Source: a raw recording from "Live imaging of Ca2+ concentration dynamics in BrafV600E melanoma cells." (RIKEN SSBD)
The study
The authors ask what triggers Ca2+ transients in mouse tumour cells, which they use as a proxy for prostaglandin E2 secretion. The collection compares tumours of different genotypes, ages and host treatments.

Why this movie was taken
It is one recording of a parental BrafV600E mouse melanoma in a C57BL/6N host given clodronate liposomes 3 days and 1 day before implantation to deplete macrophages. The subcutaneous tumour is imaged by two-photon microscopy (930 nm) in a skin flap of the anaesthetised mouse. Tumour age is not recorded (usually 3-5 days). No stimulus or drug is recorded during filming. Green: GCaMP6s in the tumour cells, brighter when cytosolic Ca2+ rises; steady brightness can also reflect expression or autofluorescence. Blue: second-harmonic signal, mainly collagen. Channel identities are inferred. Single view, 512 x 512 pixels, 0.828 µm per pixel (about 424 µm across); 21 frames, one every 60 s, 0 to 1203 s. Each frame is a maximum projection of 3 planes 5 µm apart, lightly smoothed, with fixed contrast. Events under a minute may be missed or fill one frame. Tissue motion and focus drift are not corrected.

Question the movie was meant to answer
Do melanoma cells show Ca2+ transients in a host treated to deplete macrophages, and if so, how often and where?

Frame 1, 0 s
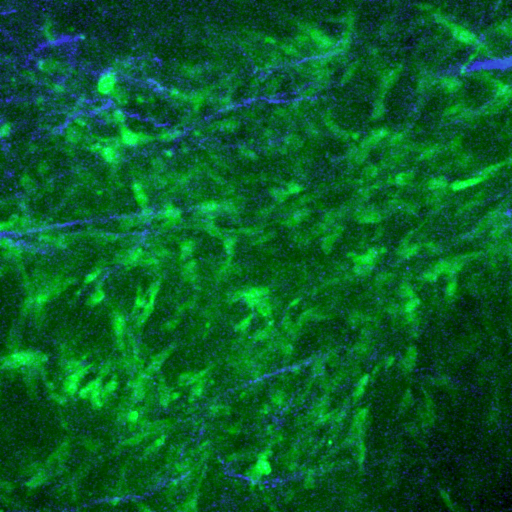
The tissue is a young subcutaneous BrafV600E melanoma, a mesh of tumour cells growing among host dermal collagen. The cells carry GCaMP6s, which brightens when cytosolic Ca2+ rises. In such cells Ca2+ generally enters from outside or is released from the ER, then pumps and exchangers clear it. A rise can activate cytosolic phospholipase A2, which frees arachidonic acid for prostaglandin E2 synthesis; that link lets the authors use Ca2+ transients as a proxy for secretion, though this movie does not measure PGE2. Clodronate liposomes kill the phagocytes that ingest them, so the recording asks whether tumour cells still signal when macrophages, a possible trigger, are depleted. Depletion itself cannot be checked here.

At the start, most tumour cells are spindle-shaped or branched and loosely aligned in oblique streams, with thin second-harmonic collagen strands running between them. Dim gaps may hold unlabelled host cells, vessels or matrix. GCaMP6s signal is moderate in most cells and strong in a scattered few, including a rounded cell and a neighbouring branched one near collagen, and a compact cluster in the close-up. These could be mid-transient, or simply express more sensor, lie better in focus, or, if rounded, be dying with sustained high Ca2+. Only a rise and fall in later frames will separate these.

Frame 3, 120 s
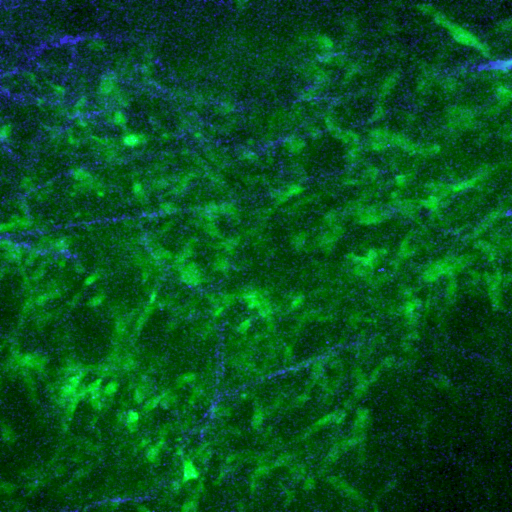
Most of the change over these two minutes comes from the tissue shifting through the focal plane, so little can yet be credited to Ca2+. Collagen strands among the upper cells fade or are replaced, a strand near the lower edge vanishes together with its bright neighbouring cell, and a forked strand appears beside the close-up cells. Collagen has no Ca2+ response, so its change reveals the drift. GCaMP6s signal also falls by about a fifth across the whole tissue, which fits drift or bleaching better than cells clearing Ca2+ together.

The rounded cell dims by 60 s and further by 120 s, more than the tissue around it. That would fit Ca2+ being pumped out after a transient, but its neighbouring collagen changes too. The branched cell loses its arms yet keeps a bright body, more likely a new slice than retraction. The best candidate for a Ca2+ rise is a triangular cell near the lower edge, moderate at 60 s and bright at 120 s. The compact cluster stays bright, favouring high sensor expression or sustained Ca2+ over a brief transient. A rise and fall should count only where neighbours and collagen hold steady.

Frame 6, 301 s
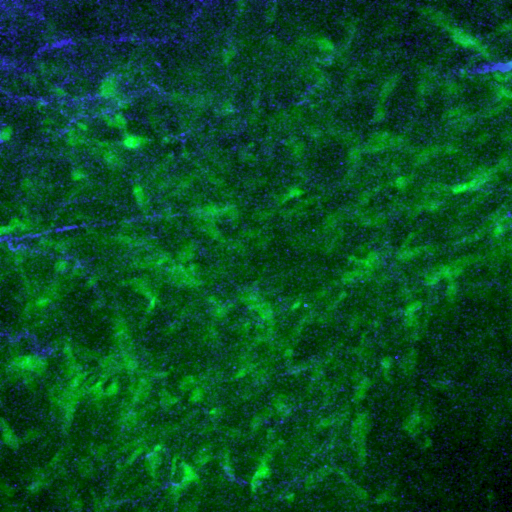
The tumour cells still give no clear, isolated Ca2+ transient, and drift through depth continues: the forked collagen beside the close-up cells fades and is gone by 301 s, while strands return near the lower edge. The triangular cell there stays bright from 120 to 301 s and gains a visible process, so my transient reading weakens; high sensor expression, better focus or sustained Ca2+ fits better. A second cell beside it brightens by 180-241 s and stays bright at 301 s. It lies where a bright cell and its collagen strand were lost after 0 s, and the strand returns with it, so the same cell has probably re-entered the imaged slab rather than raised its Ca2+.

The best candidate for a falling Ca2+ signal is a small compact cell below the cluster. It is bright from 0 to 120 s, much dimmer one frame later and indistinct by 241 s, while the triangular cell holds. Pumps and exchangers could clear Ca2+ within that minute, but part of the collagen fork fades too, so loss of focus remains possible. The cluster itself dims and shows comb-like repeats. Those probably come from tissue pulsation during scanning, and the dimming is more consistent with a different slice than with signalling.

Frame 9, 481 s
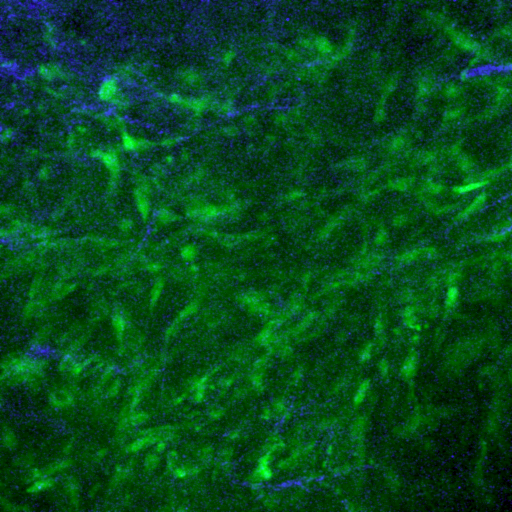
Two places in the tumour now give candidate Ca2+ transients. Beside the persistently bright cell near the lower edge, a curved process or adjoining cell is inconspicuous at 361 s, about three times brighter at 421 s and back near its starting level by 481 s. The neighbouring cell body stays bright and collagen remains nearby, so a brief Ca2+ entry or store release, cleared within a minute, is possible. The collagen changes shape, however, so a passing slice is not excluded. Left of the tumour centre, a compact cell roughly doubles its signal at 361 s alone and is dim again at 421 s, while the cells around it look much the same. That also fits a small, brief Ca2+ rise.

The triangular cell is lost by 361 s along with its process, probably because it left the slab. The upper branched cell shows its arms again, which supports my view that it never retracted. A spindle cell well below the persistent upper collagen bundle holds strong GCaMP6s signal throughout, indicating high sensor expression or sustained Ca2+ rather than transients.

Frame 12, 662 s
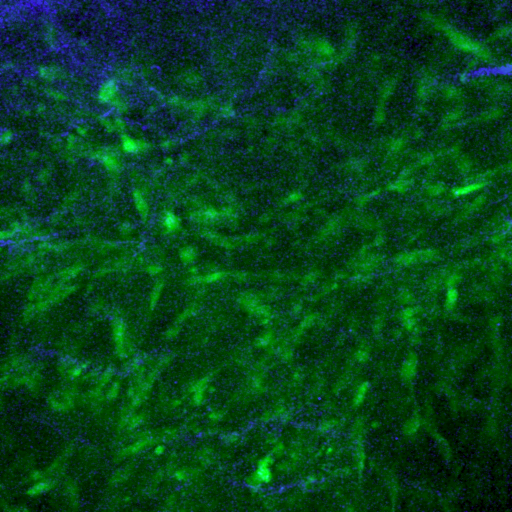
The tumour cells now give their most convincing Ca2+ transient candidates so far, mostly near the tumour centre. At 541 s two small bright profiles appear where little stood out before. At 602 s they are gone and a curved cell beside them is bright, and by 662 s that cell has faded too. By then a spindle about 45 µm away has brightened more than threefold. So has the compact cell left of centre that had brightened modestly at 361 s. The neighbouring spindles largely hold steady, which favours brief, cell-by-cell Ca2+ entry or store release cleared within about a minute over wholesale drift. The last two cells have only risen, so they need a later fall.

Near the lower edge, the curved process that flashed at 421 s brightens again at 602 s, more weakly, and fades by 662 s. This site may therefore be signalling repeatedly, about three minutes apart. A spindle below the comb-like cluster also brightens at 602 s alone.

Local slice changes or a motile cell remain possible, especially for the adjacent 541 and 602 s profiles, whose shapes differ. The succession does not establish a spreading wave. If these are transients, tumour cells can still signal in a clodronate-treated host, though residual macrophages could contribute.

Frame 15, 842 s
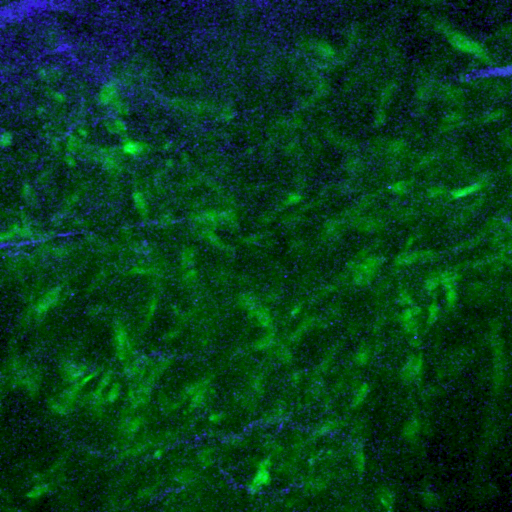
The two tumour cells that were bright at 662 s now complete a rise and fall, which strengthens the case for Ca2+ transients. By 722 s the compact cell is only a dim profile in the same place and the spindle has merged into the background. The rounded cell between them and the nearby collagen fork largely persist, so Ca2+ clearance by pumps and exchangers within about a minute fits better than wholesale drift.

At 782 s the curved process or adjoining cell beside the persistently bright cell near the lower edge lights up about fourfold, then is gone by 842 s, while that cell body and the collagen below persist. Flashes there at 421, 602 and 782 s are about three minutes apart, so one cell may be signalling repeatedly, though the same slice could have returned. A spindle below the comb-like cluster also brightens for that single frame, as does one cell within the cluster. The cluster cell is less trustworthy, because pulsation distorts it and collagen nearby shifts at 842 s. At 842 s a thin spindle brightens beside a steadily bright cell at the margin of the dark, cell-poor area; its fall is not yet seen.

Most cells stay steady, so signalling looks sparse, with no visible wave.

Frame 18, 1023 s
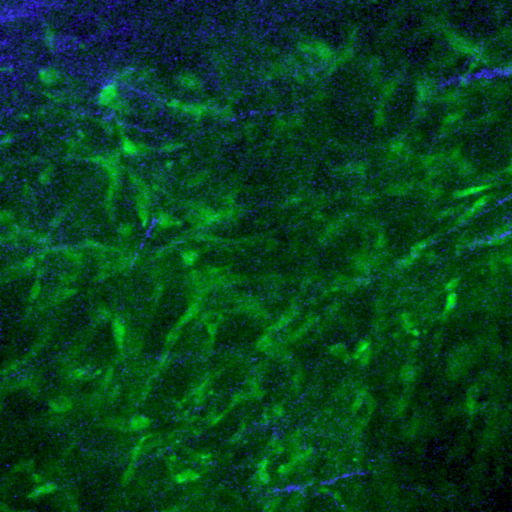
Two sites in the tumour now look like repeat Ca2+ signallers. Beside the persistently bright cell near the lower edge, the curved process or adjoining cell brightens again at 962 s and fades by 1023 s. Flashes there at 421, 602, 782 and 962 s are each about 180 s apart, which suggests slow, regular Ca2+ oscillation by repeated entry or store release. Breathing-linked motion sampled once a minute could mimic a rhythm, but the neighbouring cells show no matching one. The bright cell body also dims at 1023 s, so part of this last fall may be lost focus.

Left of the tumour centre, the compact cell that flashed at 662 s flashes again at 902 s and is faint by 962 s. Its closest rounded neighbour and the cells around it hold, so clearance within a minute fits better than drift. At the margin of the cell-poor area, the thin spindle bright at 842 s is dim by 902 s, completing another candidate.

At 1023 s the slab clearly shifts: long processes and collagen newly enter, and a pair of bright cells appears inward from that margin, which cannot yet be counted. A small triangular profile last seen at 541 s near the centre returns in this frame, so that earlier event may also have been a passing slice.

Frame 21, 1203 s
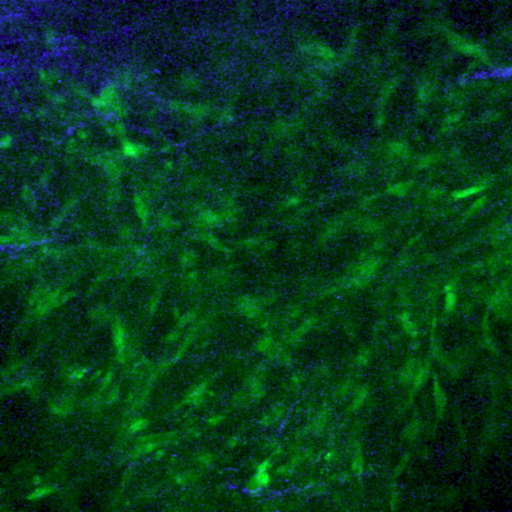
The repeat signallers in the tumour fire again. Left of the tumour centre, the compact cell reaches its brightest at 1083 s, halves by 1143 s and is faint by 1203 s. This follows flashes at 662 and 902 s and a weaker one at 361 s, so its Ca2+ rises recur at unequal intervals. The collagen beside it fades from 1023 s, but other cells mostly return to their earlier appearance, so a transient remains likely. Its rounded neighbour, about 37 µm away, also peaks at 1083 s after a gradual climb and drops within a minute. The lower-edge curved process brightens again at 1143 s, more weakly, keeping its spacing of about three minutes.

The thin spindle at the margin of the cell-poor area flares at 1083 s, as it did at 842 s, and leaves a thin process by 1143 s. The pair seen inward from it at 1023 s dims or disappears, probably with the slice. The lower-edge cell body is bright again from 1083 to 1203 s, so its dimming at 1023 s was probably lost focus. Long spindles and processes appearing at 1203 s probably entered the slab; such growth would be too fast.

Overall, the tumour probably sustains sparse Ca2+ transients after clodronate treatment, some from the same cells repeatedly, without a visible wave. Average GCaMP6s signal has halved since 0 s through bleaching or drift. Drift prevents a reliable frequency, and this movie alone cannot show whether macrophage depletion changed it.

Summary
The tumour is a mesh of spindle-shaped and branched BrafV600E melanoma cells among collagen strands. GCaMP6s reports cytosolic Ca2+, which generally rises by entry or ER release and falls as pumps and exchangers clear it; in epithelial cells such rises drive prostaglandin E2 release through cytosolic phospholipase A2 and COX2 (PMC10945702).

Until about 301 s, tissue drift explains most changes, because collagen appears and vanishes together with neighbouring cells. The best candidates are two sites that signal repeatedly. A compact cell left of the tumour centre flashes at 662, 902 and 1083 s, with a weaker rise at 361 s, while the cells around it hold. A curved process or adjoining cell near the lower edge flashes at 421, 602, 782, 962 and 1143 s, about every 180 s. Other candidates include a curved cell at 602 s, a spindle at 662 s, cells in and below the comb-like cluster at 782 s, a spindle by the cell-poor area at 842 and 1083 s, and a rounded cell at 1083 s. Most cells stay steady, and several remain bright for long periods, probably from high sensor expression or sustained Ca2+. Signalling therefore looks sparse and brief, with no visible wave.

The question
Partly answered. Melanoma cells in this clodronate-treated host probably do show Ca2+ transients. The best evidence is the compact cell's repeated rise and fall among steady neighbours, followed by the recurrent lower-edge flashes. Candidates lie near the tumour centre, to its left, around the cluster, beside the cell-poor area and at the lower edge, so no single region is clearly favoured.

I count roughly fifteen to twenty candidate events in 20 minutes, about half of them from the two repeat sites, but this is not a usable frequency: drift can mimic or hide events, one-minute sampling misses short ones, and the number of cells is unknown. In an untreated recording filmed every 6 s, many clear transients last about 30-80 s, so most would fill one frame here. The replicate clodronate-treated tumour shows far more flashing cells, so the sparse signalling here cannot be taken as the effect of the treatment. Macrophage loss is not verified, and the untreated recording differs in optics and timing, so whether macrophages influence the rate stays open.

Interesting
1. The lower-edge site flashes five times at nearly even intervals of about three minutes. It may hold a slow Ca2+ oscillator, with store release and refilling setting the pace. Confidence is moderate to low, because motion sampled once a minute could return the same slice, although neighbouring cells share no such rhythm. Fast volumetric imaging with a Ca2+-insensitive reference protein would test this.

2. The compact cell and its rounded neighbour, about 37 µm apart, are both brightest relative to the tissue at 1083 s, and other central candidates fall close together between 602 and 662 s. Neighbours might share a diffusible signal such as ATP, or be coupled through gap junctions; chance or drift could also explain it, and the rounded cell stayed steady through the compact cell's 662 and 902 s flashes. Confidence is low. Statistical tests of event spacing, then blocking purinergic receptors or gap junctions, would help.

3. The very bright rounded cell near the upper collagen dims by 120 s but recovers by 541 s, and relative to the fading tissue it is at least as bright at 1083 s as at 0 s. Its outline is irregular at 180, 962 and 1203 s and smooth in between, so slow death is unlikely. Changing focus or fluctuating Ca2+ fits better. Confidence is low. Ratiometric imaging with a death marker such as annexin V would separate these.

